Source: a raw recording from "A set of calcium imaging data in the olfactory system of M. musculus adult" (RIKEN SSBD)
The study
In vivo two-photon GCaMP imaging of sensory neuron cell bodies, their axon terminals in glomeruli, and mitral/tufted (M/T) cells, comparing activity during nasal airflow and during odors at several dilutions.

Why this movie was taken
It is one of many recordings, not chosen for what it shows, and may be uneventful. A living, tracheotomized adult mouse expresses the calcium sensor GCaMP3, probably imaged in M/T dendrites in glomeruli (inferred). Odor: valeraldehyde 1:100 (inferred from a label), for 12 s; onset near 55 s is inferred, not recorded. Artificial sniffing, one cycle per 0.6 s (inferred). Both panels show the same 342 x 24 µm strip, 0.66 µm per pixel. Top: gray fluorescence, fixed contrast, lightly smoothed. Bottom: dF/F against the mean of 48-53 s, 4 µm blur: black no change, red +30%, yellow +80%, white +150% or more, blue -25%, cyan -50%. 281 frames, 0.100 s apart, each the mean of 3 scans, from 48.0 to 75.9 s of an 81 s recording. Motion and bleaching are not corrected and detector offset is not subtracted, so shifts or drift can appear as dF/F. No structures are labelled.

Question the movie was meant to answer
Does fluorescence in this strip change around the odor period or with the sniff cycle, and if so where and when?

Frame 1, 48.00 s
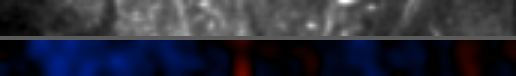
The strip probably crosses several glomeruli of the olfactory bulb, the neuropil balls where axons of sensory neurons sharing one odorant receptor excite the apical dendrites of mitral and tufted (M/T) cells. Finely textured patches tens of micrometres wide, separated by darker gaps, fit dendritic tufts filled with GCaMP3; the brighter streaks and spots could be thicker dendrites or small cell bodies, though nothing here is labelled. Glutamate from the axons depolarizes the tufts, calcium enters through NMDA receptors and voltage-gated channels, and GCaMP3 brightens, while periglomerular interneurons restrain both the axon terminals and the tufts. Because the mouse breathes through a tracheal tube, pulsed nasal airflow replaces natural sniffing. In other work, airflow alone can drive some sensory neurons, so M/T calcium may ripple every 0.6 s before valeraldehyde recruits or suppresses particular glomeruli.

No odor is expected yet, and resting activity is uneven. Calcium signal sits modestly below its baseline mean across a broad stretch covering the two neighbouring textured patches near the dimmer end, possibly a trough between airflow-driven inputs. A narrow band beside them is slightly above its mean; being so thin and next to a bright process, it could equally be tissue motion. One frame cannot separate rhythm from noise or drift.

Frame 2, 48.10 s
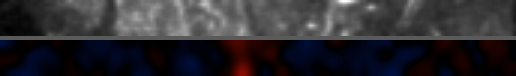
The two neighbouring glomerular patches near the dimmer end are back close to their baseline calcium level, only 0.1 s after sitting 5-10% below it. If this is neural, the next airflow pulse may be starting to drive receptor-neuron axons, whose glutamate depolarizes the M/T tufts, and GCaMP3 can begin to brighten that fast. The recovery is modest, spans both patches together and leaves no clear rise above baseline. Sideways movement is a poor explanation, because the fine texture holds its place and the neuropil beyond the two patches stays near baseline. A change of focus within the patches is harder to exclude from one step.

The narrow band beside the bright process stays about 10% above its mean, so it is not single-frame noise. With no displacement of the process, a dendrite holding residual calcium is the likelier reading. Whether the dip returns about every 0.6 s will be the real test of airflow coupling.

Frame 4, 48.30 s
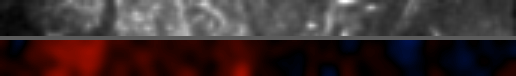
Both glomerular patches near the dim end now take in calcium, and the one nearest the dim end gains most. Its GCaMP3 signal climbs from about baseline to roughly 15% above it, 20% at most, in two steps over 0.2 s, and the strong part stops at the dark gap between the patches. Its brighter neighbour rises on the same schedule but only to about 5%, while the neuropil toward the far end stays near baseline.

A rise that differs in size across a sharp border suggests separate glomeruli, each with M/T tufts sharing one input, probably receptor axons excited by an airflow pulse, since no odor is due yet. The different strengths could reflect receptor type or local inhibition; in other work about half of glomeruli respond to airflow, to varying degrees (PMC13116878). The patches brighten without displacement of their texture, so sideways motion does not explain this, though a focus shift remains possible. The narrow band stays elevated throughout, unlike this fast rise. One rise does not yet show a 0.6 s rhythm.

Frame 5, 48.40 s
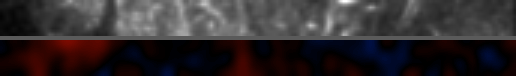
The glomerular patch nearest the dim end is already losing much of its calcium signal, just 0.1 s after its high point. Its dF/F falls to roughly half in many places. One side of the patch stays raised while the opposite side returns almost to baseline, and the brighter neighbour drops back to baseline.

A brief airflow-driven input could end this way, as receptor axons stop releasing glutamate and M/T tufts pump calcium out. The fall is steep for GCaMP3, whose signal fades over about 220-245 ms in beating heart cells (PMC4630588), though zero here is the mean of whole cycles rather than a calcium-free floor, so halving dF/F need not mean halving total fluorescence. The tissue texture has not shifted sideways, and the far neuropil, which a general movement should also disturb, stays near baseline. A small change of depth under this one patch cannot be ruled out. The narrow band beside the bright process stays raised, though less than before.

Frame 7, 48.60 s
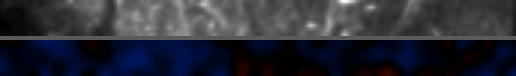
The two glomerular patches near the dim end are in a low-calcium phase again, 0.6 s after the dip that opened the movie. The brighter patch falls below its mean first, while its dim-end neighbour still holds islands of raised signal; 0.1 s later both are modestly low. One airflow cycle could do this: receptor axons release glutamate, then pause, and M/T tufts clear calcium, perhaps helped by periglomerular inhibition. Because the baseline averages whole cycles, a trough below it need not mean active suppression.

This is the first hint of the expected rhythm, but a single recurrence is weak evidence. The dim-end patch has gone from its peak to below its mean in about 0.3 s, fast but within reach of GCaMP3 if each cycle's calcium transient is brief. The far neuropil dips by only about 1% and the texture has not slid, so whole-tissue movement fits poorly. The narrow band now stays raised only at one end, and weakly, so it is fading over several tenths of a second like a slow dendritic transient.

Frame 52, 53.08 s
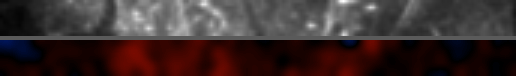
The two glomerular patches near the dim end keep cycling around their pre-odor calcium level, with no lasting rise or fall. Over the seven cycles since 48.60 s both repeat every 0.6 s, swinging about 12-14% from trough to peak, while the far neuropil swings by only about 2%. This makes a rhythm paced by the artificial sniff convincing: airflow probably drives receptor axons of both glomeruli once per cycle. In the latest cycle both are deepest at 52.78 s, about 10% below the mean, and by 53.08 s the brighter patch is about 9% above it.

Here the brighter patch recovers about 0.1 s before its dim-end neighbour, but averaged over all cycles the two are in step to within a few hundredths of a second, so no fixed delay between them is established. Neuropil in the wedge farther along cycles weakly and has risen several percent late in this period; the narrow band's early excess is gone by 49 s. Fine spots in the brighter patch look crisper at the high phase, yet sharpness elsewhere hardly follows the rhythm. That favours calcium in individual processes over rhythmic refocusing of the tissue.

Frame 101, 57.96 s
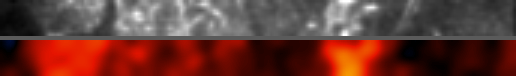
Valeraldehyde has probably reached the nose: within 0.3 s, beginning at 55.2 s, M/T tufts in two separate sites fill with calcium. The glomerular patch nearest the dim end reaches about 40% at 55.4-55.5 s and nearly 50% at 56 s. A wedge of neuropil about 70 µm beyond the earlier narrow band, beside a different bright process, rises further, to roughly 90-100% in its core at 56.7 s. By 57.96 s the dim-end patch stays about 20% up even in its trough and the core peaks near 70%. The brighter patch between them joins about 0.1 s later and more weakly, its mean raised by about 16% in the first few sniffs while it swings between about 4 and 27%. The far end gains only about 5%. Probably receptor axons in these glomeruli differ in sensitivity to the odor, and in the strongly driven ones glutamate arrives faster than M/T tufts clear calcium between sniffs.

The surrounding texture holds its place, so movement cannot explain this selectivity. The dim-end patch now leads the brighter one by about 0.04 s on average, where before odor they were in step; odor may advance its input, although a steeper rise could also look earlier.

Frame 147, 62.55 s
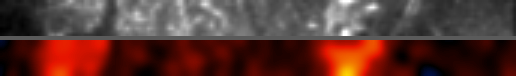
About seven seconds into the presumed odor period the same glomeruli are still driven on every sniff, but their sustained calcium is fading. The wedge stays highest, yet its lower core now reaches about 60%, up to 75% in spots, at the high phase and about 40-45% at the low phase, down from 90-100% early on. Its M/T tufts therefore still receive glutamate faster than they clear calcium between sniffs, but with less excess.

The patch nearest the dim end averages about 30% at its high phase and drops to about 12% in the trough. Its sniff-to-sniff swing, about 20%, has hardly changed since the early odor period, so the decline is mainly in the sustained component. Receptor adaptation or periglomerular inhibition could cause this. One small spot at its edge stays near 25-30% in the trough, perhaps a tuft with stronger input. The brighter patch remains modestly raised, by about 9% on average. The dim-end patch continues to lead it by about 0.05 s.

A small notch in the wedge falls below baseline where a bright profile lies; the tissue has shifted by a few tenths of a micrometre, so the notch's shape is uncertain.

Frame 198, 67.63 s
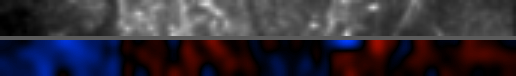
The odor-driven excitation is collapsing at all recruited sites, close to when valeraldehyde should end. It had already waned: the lower core of the wedge reached only about 55% at 66.2 s, then falls to about 30% at 67.03 s and under 10% at 67.63 s. Its M/T tufts now probably clear calcium faster than glutamate brings it in. The gradual decline during odor suggests adaptation or growing inhibition, and the abrupt final drop suggests odor withdrawal.

The patch nearest the dim end goes further. It falls from about 23% above its pre-odor mean at 66.8 s to baseline at 67.2 s, pauses, and is about 11% below at 67.63 s, its edge spot fading last, while its brighter neighbour dips and recovers to about 7% above baseline. Airflow drive therefore persists, but the dim-end patch misses its usual upswing. Its receptor axons may be adapted, or periglomerular inhibition may outlast the odor. The tissue has slid by about 1 µm over the past 2 s, which can deepen the wedge's notch. The nearly dark margin beyond the patch also falls, but it had risen with the patch during odor, so it may carry out-of-focus signal from the same glomerulus rather than reveal drift alone.

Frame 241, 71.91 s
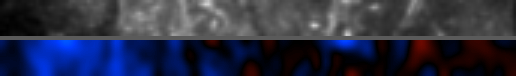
The odor-recruited wedge has lost nearly all its excess calcium, while the glomerular patch nearest the dim end stays below its pre-odor level through every sniff cycle. The wedge is back near baseline apart from a small spot, so its M/T tufts have probably cleared the calcium that valeraldehyde-driven glutamate brought in.

The dim-end patch reached its lowest point, about 22% down, at 68.3 s. It is now about 17% low on average at the troughs and 10% low at 71.62-71.72 s. It still follows the 0.6 s airflow rhythm, but its swing is about 9% against 13% before odor. Its brighter neighbour keeps most of its swing, about 10% against 12%, and climbed to 12% above baseline at 70.4 s, although its latest high phase only reaches baseline. Weakened drive is therefore mostly confined to the glomerulus that odor had strongly excited, as adapted receptor axons or lingering local inhibition would predict.

The tissue has settled about 1.8 µm from its starting position, which darkens the gap between the patches. Most of the gap's fall comes from that shift, but the patch's deficit remains after allowing for it. A focus change is still possible.

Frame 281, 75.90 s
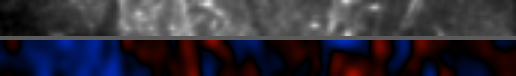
Airflow-paced calcium cycling has outlasted the odor response, and it is weakest in the glomerulus nearest the dim end. The brighter patch goes from baseline at 75.30 s to about 9% below at 75.60 s and back to about 2% above by 75.90 s, one 0.6 s cycle. Its mean has sagged to about 5% below its pre-odor level, but its swing of about 9% is close to the earlier 12%. The wedge cycles weakly with it, reaching under 10% above baseline in its core on average and up to 20% in spots, so no sustained odor excitation remains.

The dim-end patch still never reaches its old level: about 18% low in its trough and 10% low at best, swinging about 8% against 13% before odor. Both patches bottom together at 75.60 s, so the dim-end patch no longer leads as it did during odor. Its deficit appeared within about a second of odor end and has since held roughly level, which argues against bleaching or steady drift. The same patch also drops below baseline at the same time in three other valeraldehyde trials, with different amounts of sideways movement. Receptor adaptation or lasting inhibition is therefore more likely than displacement, although depth was not tracked.

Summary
In olfactory bulb glomeruli, receptor-neuron axons release glutamate onto M/T tufts; calcium enters the tufts and brightens GCaMP3. Before odor, two neighbouring glomerular patches near the dim end cycled every 0.6 s, by about 12-13% from trough to peak and nearly in step, probably because airflow pulses drive their axons.

From 55.2 to 55.5 s calcium jumped in the dim-end patch and in a wedge of neuropil farther along, beside a bright process. The wedge's core peaked near 56-57 s at roughly 90-100% above baseline and the dim-end patch near 50%. The brighter patch joined 0.1 s later and more weakly, raised by about 16% at first. All three declined unevenly during odor while still rippling. Probably their receptor axons differ in sensitivity to valeraldehyde. The excitation collapsed at about 67-67.6 s, near the expected odor end. The wedge then stayed around baseline, but the dim-end patch fell 10-20% below and stayed there through 75.90 s.

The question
Yes: fluorescence changes with both odor and sniff. The odor response is clear. The wedge and the dim-end patch are raised from about 55.2 to 67 s, close to the expected 12 s, the brighter patch less, and other neuropil by only about 5%. Three other valeraldehyde trials repeat this pattern. That selectivity argues against movement or bleaching.

The sniff rhythm is also clear. The dim-end patch and its brighter neighbour cycle at 0.6 s before, during and after odor, and the wedge ripples strongly during odor. Sideways movement at that rhythm is below 0.1 µm and the far neuropil cycles by only about 2%, so motion is an unlikely cause, although depth was not tracked. Airflow and odor times were not recorded, so pacing by either is inferred.

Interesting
1. The sustained calcium declines during odor more than the ripple does. In the dim-end patch the mean halves, from about 34% to 16%, while the swing falls only from 22% to 18%. Receptor adaptation or growing inhibition could do this. The decline is certain, its cause unknown; in another GCaMP study, reduced glomerular responses after a 30 s odor were traced to the receptor neurons (PMC4585128). Imaging axon terminals and M/T tufts together, with presynaptic inhibition blocked, would separate these.

2. Odor shifts timing. The dim-end patch leads its brighter neighbour by about 0.05 s during odor, but the two are within about 0.03 s before and after, in this trial and three others. Odor might advance input to the strongly driven glomerulus, though a steeper rise could mimic an advance. The shift is repeatable but smaller than one sample interval. Faster scans aligned to recorded airflow, with an odorless control, would test it.

3. The dim-end patch stays below baseline for over eight seconds after odor, and its airflow swing shrinks from 13% to 8% while its neighbour's falls only from 12% to 9-10%. The drop coincides with odor end in all four trials. In this one the tissue also slid by about 1.8 µm, which explains most of the darkening of the adjoining gap but not the patch's deficit. Receptor adaptation that also weakens airflow responses, or lingering inhibition, is likely. A calcium-insensitive reference to exclude focus change, then blocking GABA receptors, would decide.

